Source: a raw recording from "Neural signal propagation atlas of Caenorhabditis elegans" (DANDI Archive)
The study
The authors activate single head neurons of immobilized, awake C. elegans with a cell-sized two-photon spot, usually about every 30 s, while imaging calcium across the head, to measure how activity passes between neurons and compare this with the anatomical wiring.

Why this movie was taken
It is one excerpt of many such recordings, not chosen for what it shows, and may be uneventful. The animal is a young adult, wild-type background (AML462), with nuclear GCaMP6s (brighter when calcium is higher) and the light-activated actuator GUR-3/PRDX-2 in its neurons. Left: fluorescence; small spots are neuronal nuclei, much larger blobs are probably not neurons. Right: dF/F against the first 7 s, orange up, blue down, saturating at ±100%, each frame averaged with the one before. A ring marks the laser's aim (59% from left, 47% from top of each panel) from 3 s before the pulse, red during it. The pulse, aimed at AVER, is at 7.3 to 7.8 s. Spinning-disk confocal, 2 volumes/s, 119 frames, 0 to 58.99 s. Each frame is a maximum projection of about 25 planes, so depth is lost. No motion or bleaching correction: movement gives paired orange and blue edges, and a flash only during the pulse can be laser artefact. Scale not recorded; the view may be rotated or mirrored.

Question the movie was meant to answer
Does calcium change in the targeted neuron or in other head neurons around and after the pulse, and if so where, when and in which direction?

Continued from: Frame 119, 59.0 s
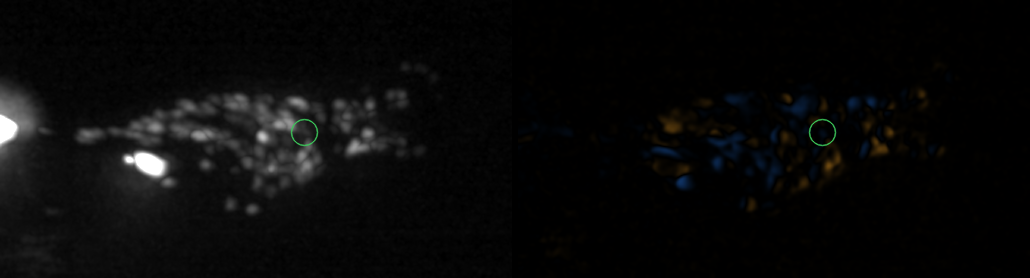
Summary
In the worm's head ganglia, neurons exchange signals through synapses, gap junctions and neuropeptides, and nuclear GCaMP6s reports their calcium with some delay. The network was near baseline until 7.3 s. AVER's site flashed during the pulse and collapsed by 8.5 to 9.5 s, so much of that was probably laser-excited sensor light. A slower brightening within the laser's aim then began at about 11 to 12 s, reached about one and a half times baseline at 14 to 19 s, and ended by about 28 s.

From about 8.5 s, an isolated neuron at the ganglion's edge, a dimmer one just inside it and a distant one across the gap gained calcium. The isolated and distant cells reached about four times their resting brightness by about 12 s. The isolated one began to fall after 13 s and was nearly at rest by 28 s; the distant one faded by about 25 to 28 s. The inner one peaked at about 9.5 s and was gone by about 17 s. A separate, adjoining neuron rose from 12.5 s to about three times its resting level and recovered by about 50 s. Another, facing the large bright body, rose from about 11 to 13 s, peaked near 19 s at over twice its resting brightness and was back by about 28 s. By 59 s no strong transient remained.

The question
The movie answers this partly. AVER probably rose, but late and modestly. The rise persisted when the head was calm, at a time when most ganglion nuclei changed by only a few per cent. In recordings of other worms from the same study, six of nine pulses gave the same sequence at their targets: a flash that collapsed, then a sustained rise starting roughly one to five seconds after the pulse. Two cautions remain: the slow gain is centred slightly off the flash, so it may come from a cell touching AVER, and some neighbouring nuclei changed as much.

Other neurons did change, and the clear changes were upward. The frames from 9.5 to 12.0 s show this best, with compact, mostly unpaired gains in the isolated and distant neurons that survived a calm phase of the head. No decrease can be called inhibition. With one pulse, and with these neurons rising before AVER's nuclear signal, the movie cannot show that AVER caused their rises.

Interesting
1. Neurons answered on different schedules: the isolated one recovered over roughly 15 s, the first inner one over about 7 s, while its neighbour started about 5 s after the pulse and lasted over 30 s. This could mean different synaptic drive, peptide signalling or calcium clearance. I am fairly confident of the difference, but not its cause. Repeated pulses with tracked nuclei, in wild type and *unc-31* mutants defective in dense-core vesicle release, would test it.

2. The isolated and distant neurons brightened two to three seconds before the slow rise at AVER's site. A nuclear lag in AVER, stray activation light reaching those cells, movement feedback or spontaneous activity could explain this order. Confidence in any one is low. Off-target pulses, actuator-free worms, paralysed worms and AVER voltage recordings would separate them.

3. A nucleus on the ganglion's edge side, some way from AVER, doubled at about 20 s, partly subsided, rose again to a peak near 46 to 50 s and fell by 53 s. Two separate rises suggest spontaneous activity rather than a response to one pulse, but depth drift could mimic them. Confidence is low to moderate. Longer recordings without pulses and three-dimensional tracking with NeuroPAL identities would decide.

